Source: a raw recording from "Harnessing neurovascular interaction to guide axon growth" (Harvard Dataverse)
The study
The authors grow microvessels of human brain endothelial cells (hCMEC/D3, unlabelled) and GFP-labelled human brain pericytes in collagen/hyaluronan gels inside microfluidic devices, and test their barrier function. No neurons or axons are described in this assay.

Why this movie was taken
It is one of several stage positions in a barrier assay; fields from one device may overlap, and not every field need contain a lumen. The gel is low-hyaluronan (exact concentration not given), grown without flow to day 5. 4-kDa FITC-dextran with 10 U/mL thrombin, a treatment intended to challenge the barrier, is perfused through the gel, outside the vessels, at 1 µL/min. Cells and dye are inferred from the paper. Grey is 488 nm fluorescence: GFP (bright cells) and dextran (diffuse) share one channel; dye-excluding cells or lumens look dark. Single confocal plane, 61 frames, 60 s apart, 0 to 60 min; time 0 is frame 1 and perfusion onset is unrecorded. 0.82 µm/pixel. Smoothed and shrunk, one fixed contrast, gamma 0.7. Not registered: gel or focus drift can shift cells or take them out of the plane. Brightness is not comparable with other movies.

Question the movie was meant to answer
How is dextran signal distributed inside and outside the microvessels over time when thrombin is present?

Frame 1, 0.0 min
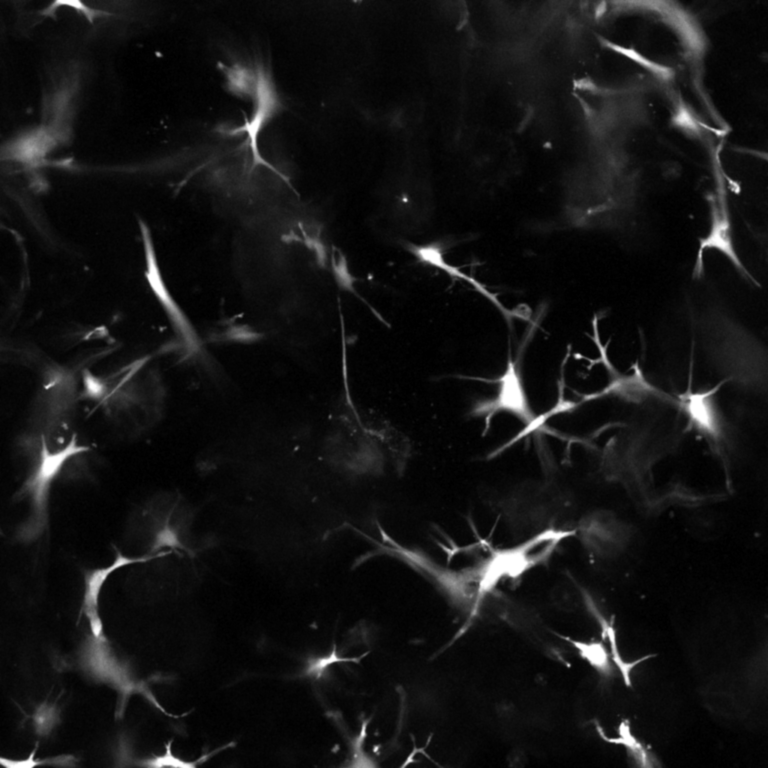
The bright, branched cells are the GFP-labelled brain pericytes, which share this soft gel with an unlabelled partner, the hCMEC/D3 endothelium. In brain capillaries, endothelial cells seal a lumen with tight and adherens junctions, while pericytes wrap the outer wall and help keep it tight. The assay runs the leak test inwards: 4-kDa dextran, small enough to diffuse readily through the gel, arrives from outside the vessels, so a sealed lumen should stay dark while the gel brightens. In other endothelia, thrombin cleaves PAR1, and Rho-driven actomyosin tension then pulls junctions apart; here that would let dextran enter faster.

At this moment little dextran seems to have reached the field, because the gel between cells is nearly as dark as anything that could be a lumen. The pericytes are well spread, with compact bodies and long, forked processes, some meeting those of neighbours, so they show no obvious rounding or collapse. Several curve around dark spaces, notably the arched cells at the upper right and lower left, and probably follow vessel walls, although cells bending through empty gel would look the same. Until dye outlines the unlabelled endothelium, neither a lumen nor its barrier can be judged.

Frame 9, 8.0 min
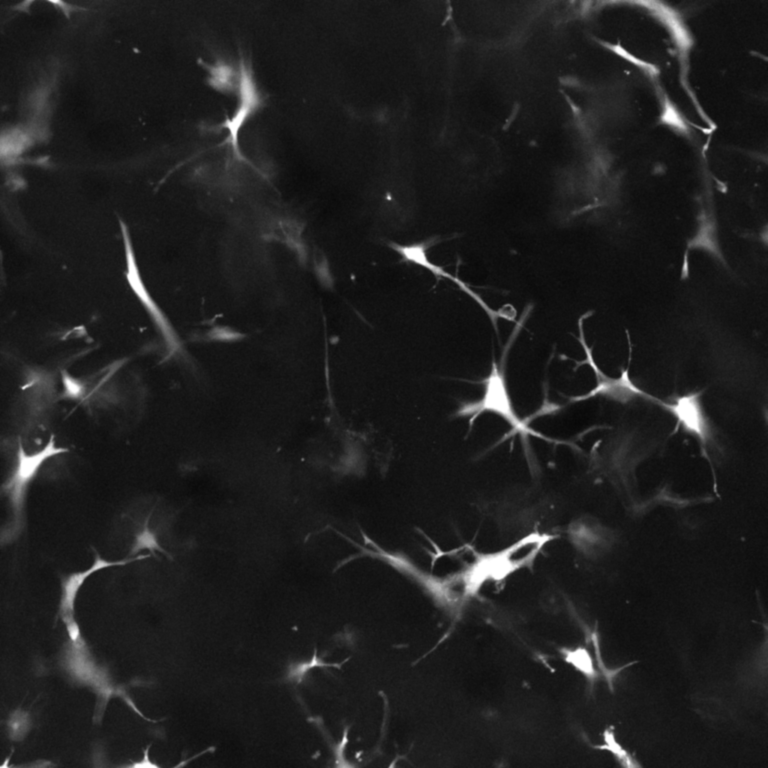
Dextran is now probably entering this part of the gel. The space between the pericytes stays almost black for about the first four minutes, then lifts to a faint haze by 7 to 8 minutes, already about one and a half times as strong on the left of the field as on the right. Such a lag and slope fit tracer spreading from one side, although uneven illumination could add to the difference. Haze reaching the whole field within minutes fits a 4-kDa molecule moving easily through the loose matrix. A few patches remain darker than the gel, for example above the lower-left arched pericyte, and may be dye-excluding endothelium or lumens. None has a clear wall yet, so barrier function still cannot be judged.

The pericytes keep their bodies and branches, with no clear rounding or retraction. They shift together to the left, farther on the left side, and their spacing grows by about 1% in both directions, which suggests the gel is moving and expanding, not that cells are migrating. Some processes fade while others sharpen, as expected if the gel also moves through the focal plane; this is not evidence of thrombin-driven contraction.

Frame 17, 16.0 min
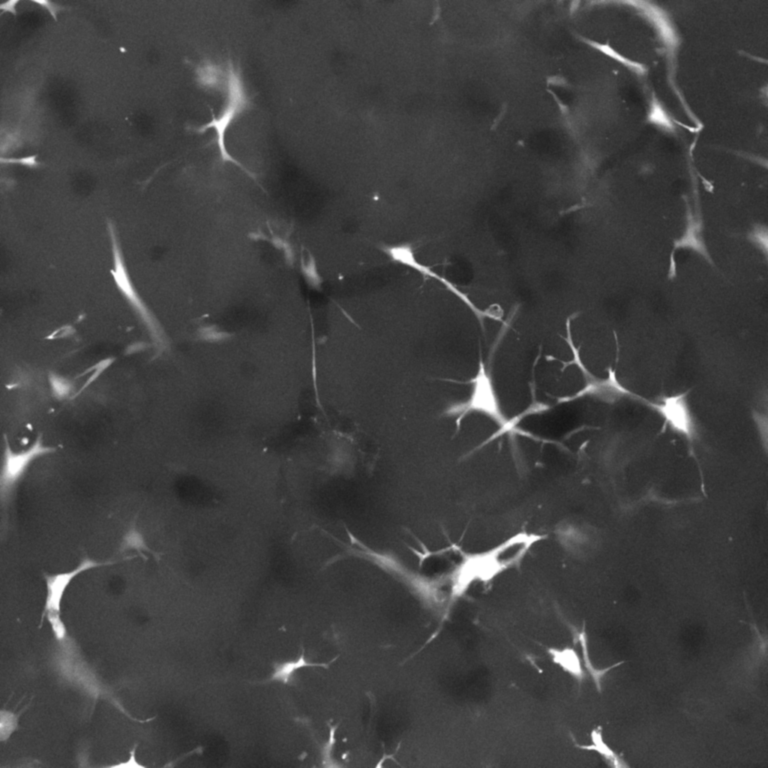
Dextran is now loading the gel steadily, and its rise reveals the unlabelled partner as dark shapes that keep the tracer out. The gel brightens in every frame without a plateau, so the 4-kDa tracer has not yet equilibrated between channel and matrix. The clearest excluded space lies under the processes linking the star-shaped pericyte to its right-hand neighbour. Others sit within the loops of the lower-middle pericyte and along a band running from the central thin pericyte toward the forked one. Such close contact with pericytes fits endothelium, while the scattered rounded spots may be single cells or cords cut across.

None of these spaces visibly fills, so the frames show no gross leak under thrombin. That is weak evidence for a barrier, because intact cytoplasm also excludes dextran and no wall separates a lumen from a solid cord. The pericytes keep their branched shapes as the gel continues to drift left.

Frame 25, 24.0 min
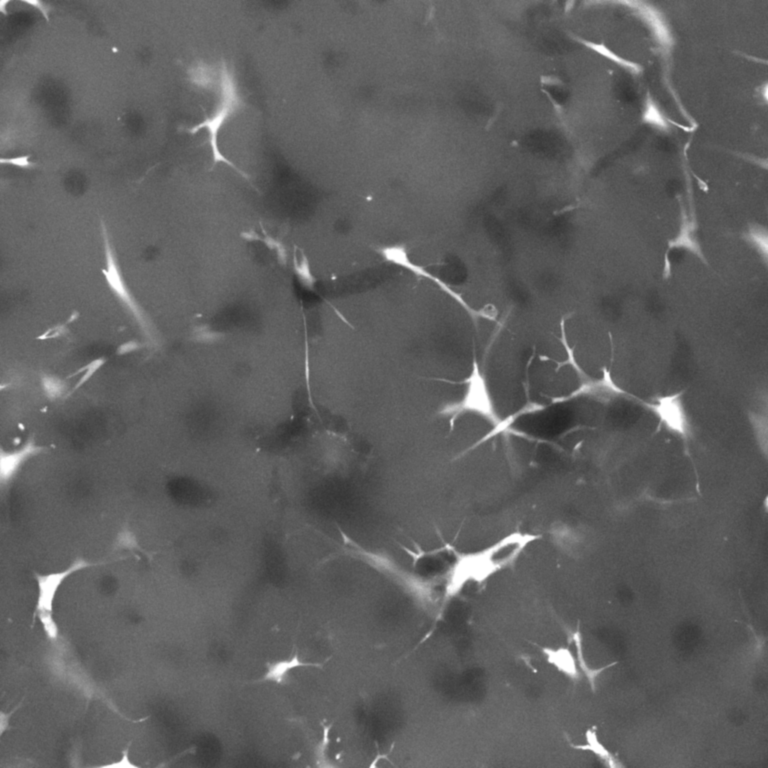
Dextran keeps accumulating in the matrix at a fairly even pace with no plateau, and the unlabelled cells, presumably endothelium, still hold it out. The gel is brighter toward the left, but by only about a quarter, less than at 8 minutes. A difference that shrinks as loading proceeds fits tracer arriving from that side better than uneven illumination, which should keep it constant. Against this background, the band beside the central pericyte now reads as a continuous short tube or cord with pericytes at both ends; it meets a darker node that also carries a short lower stub. Fainter bands lie beside the upper-right pericyte chain and below the star-shaped cell.

The space under the star-shaped cell's processes brightens at a steady two-fifths or so of the neighbouring gel. Out-of-focus dextran above and below would give such a fixed share, whereas opening junctions should raise it, so no sudden failure is visible after 24 minutes of imaging. Slow leakage remains possible, and a solid cord would stay dark too.

The pericytes keep their branches. They drift left again, more on the left side, which supports continued gel deformation over cell contraction.

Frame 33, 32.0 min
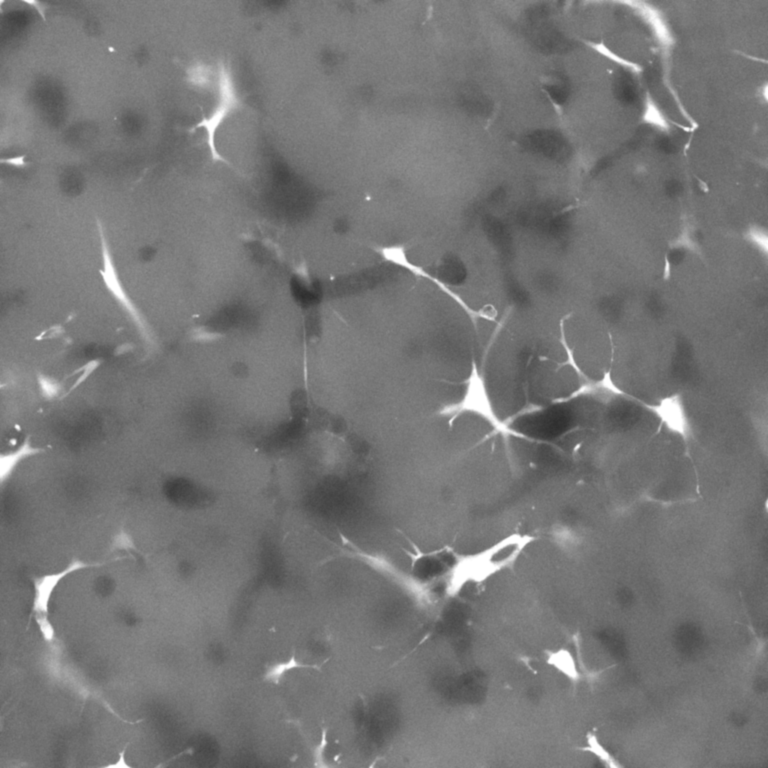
The endothelial structures, presumably, still exclude dextran while the matrix around them keeps filling, only slightly more slowly than before, so tracer supply has not levelled off. Growing contrast now shows more of the network: the short cord beside the central pericyte, the darker node at its end and the lower arm, alongside a thin pericyte process, stand out together. Another winding band is clearer to the right. Such branching, with pericytes at the node and along the arms, fits a capillary-like plexus better than scattered single cells, but does not show that it is hollow.

The cord is less dark than its node, yet it brightens at a constant two-thirds or so of the nearby gel, with no advancing front of dye; partial depth in the focal plane could explain this without leakage. The space beneath the star-shaped pericyte also keeps its lower share, so thrombin has caused no visible abrupt barrier failure.

Pericytes at the node and in the upper-right chain dim without rounding or pulling in, most likely because they leave focus. The leftward drift has almost ended: only the left side still creeps left, so the field keeps widening, consistent with continued gel strain.

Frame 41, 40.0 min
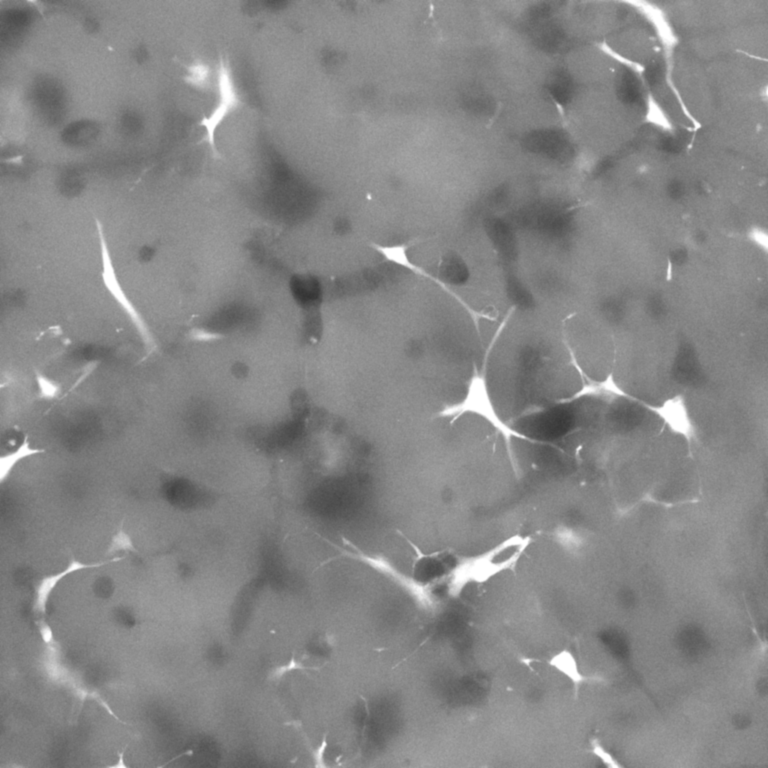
The matrix is still taking up dextran, about a fifth more slowly than in the previous interval but without a plateau, while the presumed endothelium keeps excluding it. The early left-to-right difference in the gel has nearly gone, which further favours tracer that arrived from the left over uneven illumination. The space under the star-shaped pericyte still brightens at only two-fifths or so of the gel's rate, so 40 minutes of imaging show no sudden filling that would mark wholesale junction opening. A slow leak, or a solid cord with no lumen to fill, remains possible.

More of the unlabelled network comes into view: the node and its short lower arm gain firmer edges, a third arm emerges from the node toward the upper-left pericyte, and a forked cord sharpens left of the lower-middle pericyte. A rounded dark body near the lower-right pericyte now has a thin tapering tail, so this one is probably an elongated cell or sprout, not a vessel cut across.

The left side is now nearly still while the right side edges rightward, so the spacing between cells keeps growing at about the same rate and the gel is still expanding. The thin process below the node fades while others sharpen and pericyte bodies stay spread, which favours focal change over thrombin-driven retraction.

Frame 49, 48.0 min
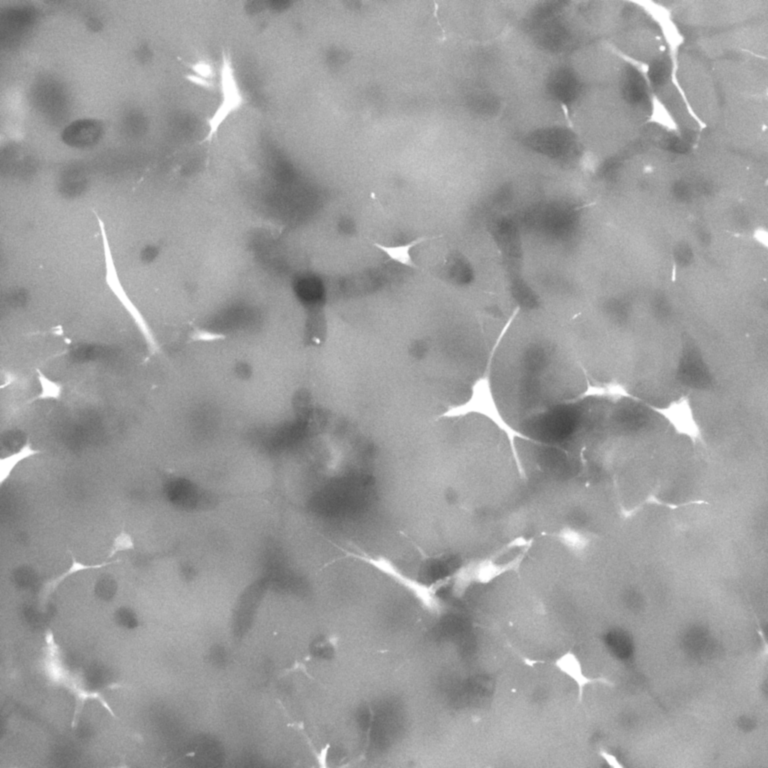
Dextran loading of the matrix is not steady in this interval: it quickens between about 40 and 45 minutes, then slows again. Two other thrombin fields, presumably from the same device, quicken at the same time, so a shared cause such as tracer supply or illumination is likelier than a local event. The presumed endothelium still excludes the tracer: the space under the star-shaped pericyte lightens only in its usual proportion, and the node and its three arms stay dark with no dye front moving along them, so no abrupt barrier failure is visible at 48 minutes. One oval profile near the upper-left pericyte is now sharply outlined, with a dark rim and paler centre. It could be a small lumen holding dye or just a cell in section. Thin dark strands, one already forked, also show beside the upper-right pericytes.

The central pericyte's long process fades over several minutes while its body stays in place, and the lower-left arched pericyte loses its middle as its lower branches sharpen. This mix fits a shifting focal plane better than thrombin-driven retraction.

Cells now move rightward, most on the right side, so the field is still widening. Swelling or perfusion pressure could drive it.

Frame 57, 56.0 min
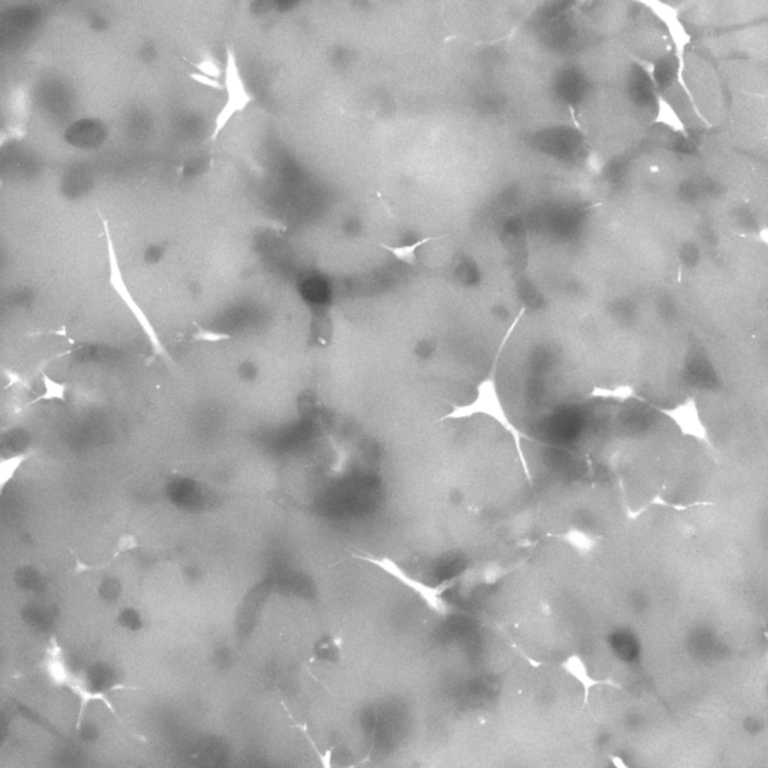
Dextran is still entering the matrix, at little more than half the pace of the previous interval, while the presumed endothelium keeps most of it out. The space beneath the star-shaped pericyte remains clearly dark. The lower arm softens and lightens a little relative to the gel, but the node and the arm running toward the upper-left pericyte do not, and no dye front runs along any of them. Focal drift or out-of-focus dextran explains this as well as slow leakage does, so thrombin has still produced no visible abrupt failure.

The oval profile near the upper-left pericyte keeps its crisp outline, but its inside has evened out: the darker part lightens while the paler centre hardly brightens as the gel around it fills. A small dye-filled lumen is therefore less likely than a cell passing through focus. Elsewhere the forked cord resolves into an arch as its second arm sharpens, and the thin, curved dark strands beside the upper-right pericytes become clearer; they may be slender endothelial sprouts.

The right half of the looped lower-middle pericyte fades gradually, without pulling toward its sharp left half, which favours loss of focus over retraction. Cells again move rightward, farther on the right, so gel strain continues.

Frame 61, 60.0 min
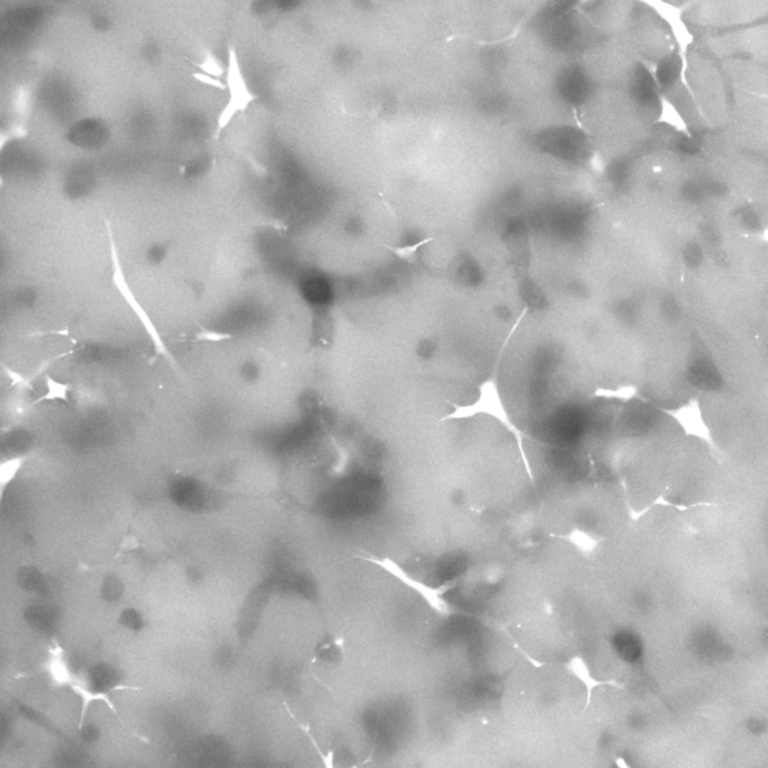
Dextran still reaches the matrix at the end of the hour: the gel gains about another 5% over these four minutes, about as fast as in the preceding interval, so equilibration is not shown. The presumed endothelium remains darker than its surroundings: the space beneath the star-shaped pericyte, the node and its arms, and the arched cord show no advancing dye front or sudden filling. Thrombin has therefore caused no visible wholesale barrier failure here, though slow leakage cannot be excluded, and without a resolved lumen or a matched untreated comparison the result cannot establish an intact barrier.

Beside the upper-right pericytes, the slender forked strand keeps its shape and position relative to its neighbours and only gains a little contrast, so no sprout growth is evident in four minutes; a branching sprout remains a guess. A small lower-left pericyte fades while an upper process sharpens, again suggesting focal drift. Pericyte bodies stay spread, so retraction is not evident. The cells shift slightly rightward, a little farther on the right, so the slow expansion of the gel continues.

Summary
Endothelial cells normally seal a lumen while pericytes support its outer wall. In other endothelia, thrombin opens junctions through PAR1 and Rho-driven contraction [PMC8987612]. Here, 4-kDa dextran tests that barrier from the outside. The gel stayed almost black for about four minutes, showed a faint haze by 8 minutes, then filled progressively. The left side led at first and the difference had nearly gone by 40 minutes, which fits tracer arriving from that side. Loading slowed after about 30 minutes, quickened between 40 and 45, then slowed again, with no plateau by 60.

As the matrix filled, unlabelled, dye-excluding structures emerged, presumably endothelium: rounded bodies and a cord with a dark node by 16 to 24 minutes, a third arm and a forked cord by 40, and a slender fork by 48. They often lay against pericytes. None filled suddenly; the main spaces lightened roughly in proportion to the gel.

Pericytes kept spread bodies with no evident rounding. Many processes faded as others sharpened, most likely because the focal plane shifted. The gel moved left, then right (the right side turning near 28 minutes, the left near 36 to 40), and expanded across the hour by about 4% in one direction and 3% in the other, so displacement cannot be read as contraction or migration.

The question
The movie answers this partly. Outside the presumed vessels, dextran signal rose from near black at 0 minutes to a bright, uneven haze at 60, as the 16, 32 and 48 minute frames show. The space beneath the star-shaped pericyte kept near two-fifths of the neighbouring gel's rise from 16 to 60 minutes and the cord near two-thirds, with no advancing dye front, so there was no visible wholesale barrier failure.

The distribution inside lumens remains unanswered, because no lumen wall was resolved and solid cells or cords also exclude dextran. A high-hyaluronan field without thrombin does show a tube with paired dark walls and a brighter core, so a dye-holding lumen can be recognised in this assay; nothing as clear appears here. Ordinary hCMEC/D3 monolayers are only moderately restrictive [PMC7449095], so steady exclusion of a small tracer may reflect solid cell mass as much as tight junctions. Out-of-focus dye and focal drift could hide or mimic slow leakage. Without a matched untreated comparison or known perfusion onset, thrombin's effect cannot be isolated.

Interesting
First, the node stays darker than its three arms. It may be a branch running through depth, so that more of the light path excludes dye, or simply a thick cell body. I am moderately confident that it is a junction, but not that it is hollow. Z-stacks with CD31 and a luminal tracer would tell.

Second, pericytes contact rounded dark bodies as well as cords: the lower-middle pericyte loops around one at 16 and 32 minutes, and the lower-left pericyte borders another at 60. They may be recruited to endothelial cells before tubes form. Contact in projection is fairly clear, but cell identity and recruitment are uncertain; two-colour time-lapse during days 0 to 5 could test this.

Third, the soft gel expands in both directions while it drifts, which fits swelling better than a pull along one axis and is the opposite of what stronger cell traction should do. I am fairly sure of the expansion but unsure of its cause. Embedded beads, with flow on or off and with or without thrombin, would separate fluid loading from cell traction.

